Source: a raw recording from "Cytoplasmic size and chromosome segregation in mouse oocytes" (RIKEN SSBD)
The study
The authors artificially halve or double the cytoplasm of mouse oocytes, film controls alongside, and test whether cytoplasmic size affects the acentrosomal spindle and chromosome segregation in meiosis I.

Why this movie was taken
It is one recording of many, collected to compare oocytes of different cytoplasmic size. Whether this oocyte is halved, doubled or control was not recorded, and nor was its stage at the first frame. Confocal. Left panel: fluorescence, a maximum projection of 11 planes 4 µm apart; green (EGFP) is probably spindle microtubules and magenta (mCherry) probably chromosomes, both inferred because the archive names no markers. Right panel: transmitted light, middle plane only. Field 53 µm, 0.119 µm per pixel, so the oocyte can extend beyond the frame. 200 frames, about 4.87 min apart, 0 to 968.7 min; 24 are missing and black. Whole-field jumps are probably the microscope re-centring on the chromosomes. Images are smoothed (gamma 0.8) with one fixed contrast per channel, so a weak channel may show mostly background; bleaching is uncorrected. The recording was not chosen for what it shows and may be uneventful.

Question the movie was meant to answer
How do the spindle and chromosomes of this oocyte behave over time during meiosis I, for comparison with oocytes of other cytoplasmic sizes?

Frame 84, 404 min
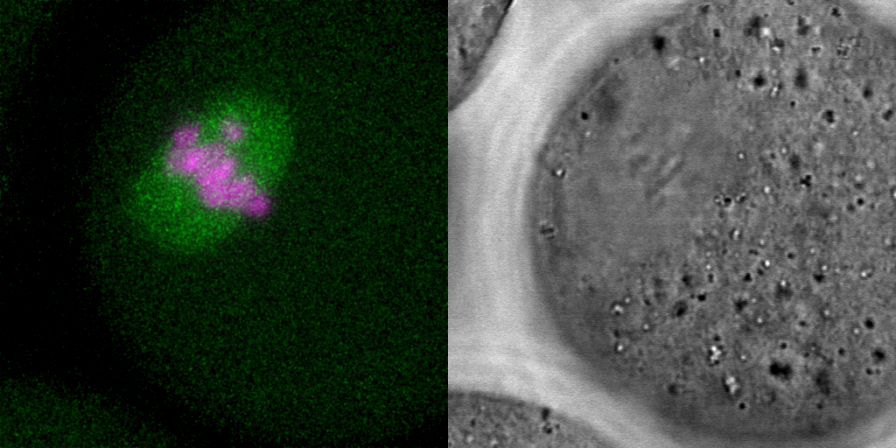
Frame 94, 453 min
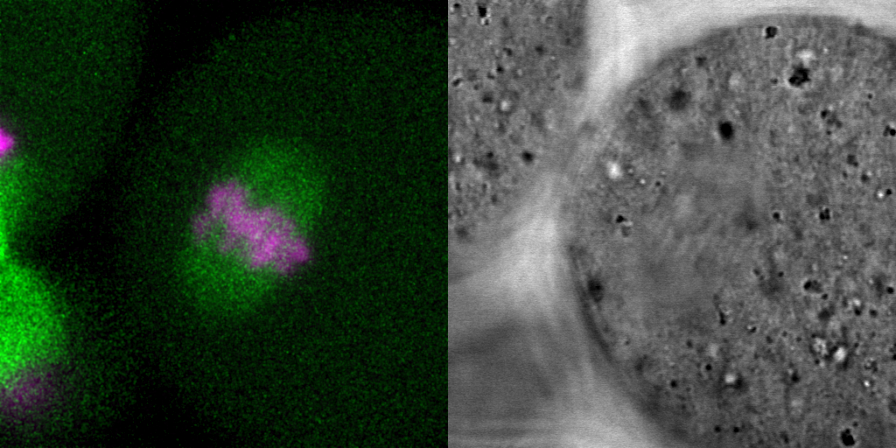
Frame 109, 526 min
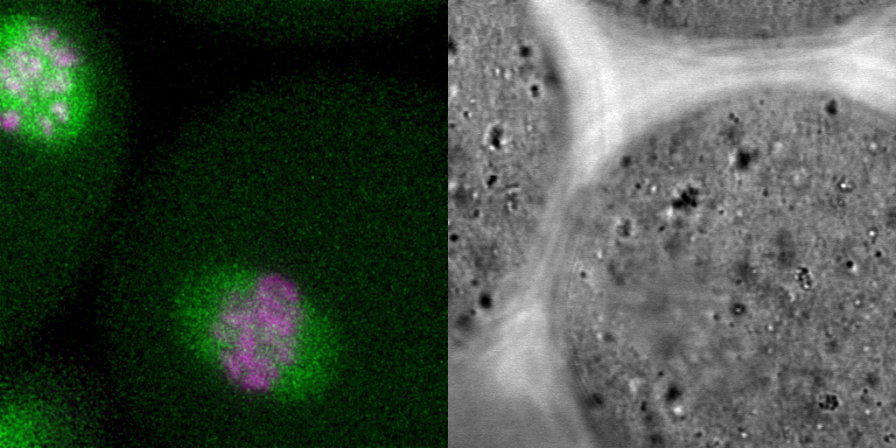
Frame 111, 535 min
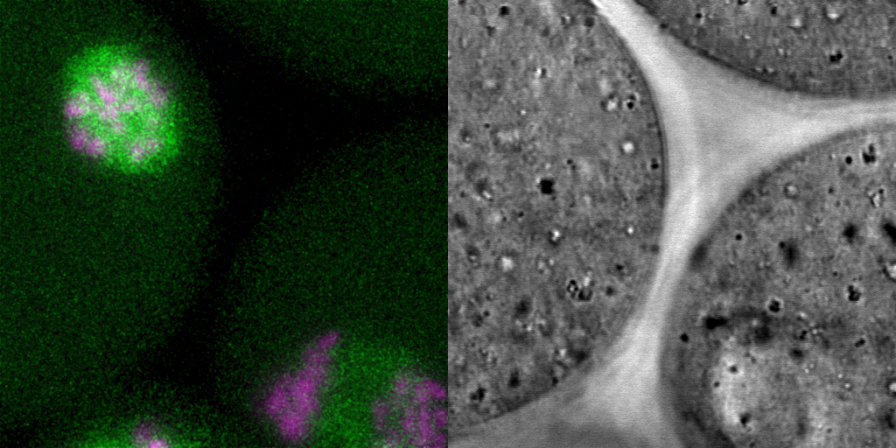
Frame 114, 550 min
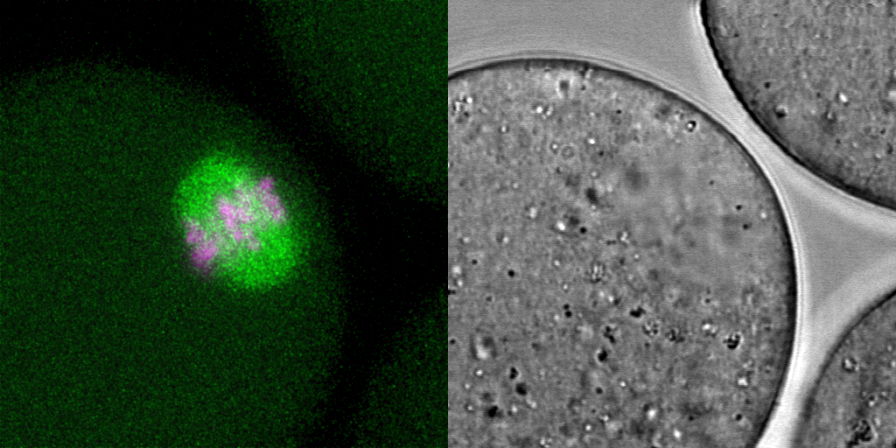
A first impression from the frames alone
The spindle swings from roughly parallel to the cortex to pointing at it just before anaphase I, while still far from the cortex. Seen: in most views from 355 to 497 min the spindle lies more nearly parallel to the nearest cortex than perpendicular to it. Between 501 and 526 min it swings about 65°, more than half of it in the last 5 min. At 531 min two chromosome sets are about 12 µm apart on an axis pointing at that cortex, with the spindle centre still about 17 µm away. Known: other mouse oocytes show actin-driven spindle movement after anaphase onset. Inference: the turn may be an orientation step linked to anaphase onset, which would choose the extrusion site before migration. Against this, the spindle had made similar swings earlier without anaphase, so the timing may be chance. Depth is also unresolved.

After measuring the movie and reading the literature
Spindle turns before anaphase, perhaps by chance
In one small mouse egg cell the division spindle swung about 65 to 75 degrees in the 25 minutes before its chromosomes separated and ended slanted towards, not pointing squarely at, the nearest cell edge, but it had tipped towards the edge more briefly at least twice before, and none of three other cells tipped towards the edge at that stage.

What could not be tested comes first. The images are maximum projections of one oocyte, the other oocytes' sizes are unknown, and the field leaves this one before any polar body could be seen. A causal link between turning and anaphase is therefore untested, and some of the apparent turn could be tilt flattened by projection.

The turn itself is seen. In this oocyte, about 54 µm across and so probably halved (inference), the spindle axis turns 62-63° and the plate normal 75° between 502 and 526 min, 41-43° of it in the last interval. Five minutes later two sets are 11.9 µm apart, 16.7 µm from the cortex, on an axis 28° from the radius: slanted towards the cortex, not pointing squarely at it.

Relative to the cortex, the story changes. The cortical angle fell from about 80° to 32-39° one step earlier, at 107-108, mainly because the spindle shifted position. During the large final turn its bearing round the oocyte moved by about the same amount, leaving the cortical angle at 33-35°. The fluorescence and transmitted-light outlines agree.

Is it special? Two results say it might be: the last two metaphase frames have the lowest cortical angles of 35, and the obliquity persists into anaphase. The largest earlier swing, frames 79-84, hardly changed the cortical angle, so it is only a partial precedent. Other results say it is not: two earlier falls of at least 30°, at 86-88 and 103-105, reached 48-49° and reversed, and swings of about 50° or more occurred without anaphase. None of three other oocytes tips towards the cortex: two enter anaphase about parallel to it and the third turns away.

The granule test recovers imposed rotations in 12 of 12 control pairs, and in those frames the cytoplasm rotates little, so the spindle usually moves within the cell. At 108-109 the test fails, and rolling of the contents cannot be excluded. Frame 109 may already be early anaphase.

The nearest paper opened, PMC6168559, reports perpendicular, non-perpendicular and central spindles at meiosis I anaphase onset, with migration afterwards; PMC7341875 analyses only spindles that do not turn. The source abstract does not mention orientation, and the paper could not be opened. Wandering remains the likelier reading, at about 60%. Deciding needs 3D axes from many oocytes aligned to anaphase onset.

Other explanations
1. Orientation step linked to anaphase onset, about 20%. For: lowest cortical angles at the end, sustained; largest step at the boundary; frame 109 may be earliest anaphase. Against: two earlier similar falls, final 28-32° offset, 0 of 3 other oocytes.
2. Oocyte contents rolled with the spindle at 108-109, about 15%. For: bearing and axis turn together by about 40°. The granule test recovers imposed rotations of 0, 20 and 40° in 12 of 12 pairs from frames 71-83, so it works there, and it shows real rotation usually of 0-5° in those frames: most of those turns are spindle movement. At 108-109 it is indecisive (best +12°, peak 0.11 against 0.09).
3. Tilt out of plane as the main cause, about 5%; a contribution is likely. For: aspect ratio rises from 1.35 to 1.49 and the plate broadens at 109. Against: plate edge-on at 104-108, and the sets separate along the new axis.
4. Stage re-centring or outline fitting: rejected. Translation cannot turn an axis, and two optical channels give the same bearing changes.

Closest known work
PMC6168559 (passages read) is nearest: mouse meiosis I, spindle orientation to the cortex scored at anaphase onset. Most spindles are perpendicular (within 10°), others are not, and some are central; actin-driven migration follows onset. Same: an oblique, distant spindle entering anaphase. Left as new: the time course of turning in the last 25 min of metaphase, in one probably halved oocyte.
PMC7341875 (passages read): spindle speed rises about 8-fold after onset; only spindles keeping one orientation were analysed, so turns are neither reported nor excluded.
PMC3179692 (passages read): rotation to perpendicular, but in meiosis II after onset.
PMC8448345 (abstract only): RhoA/Cdc42 spindle rotation in meiosis II.
PMC6959240, PMC7054987 (abstracts only): actin- and vesicle-based forces that could move the spindle.

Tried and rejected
Spindle segmentation after anaphase (frames 110-112) gave false axes (51°, 64°) and was replaced by a two-set fit. That fit splits metaphase plates lengthwise (main 109, other2 148) and is not used there; frame 111 is clipped by the field edge. Ignored: plate normals after separation (other2 150, other4 84-86) and axes of round spindles (other3, aspect about 1.1). Granule correlation is unusable at 108-111. Dropped from the first version: that the earlier 79-84 swing was equivalent relative to the cortex; it was not.

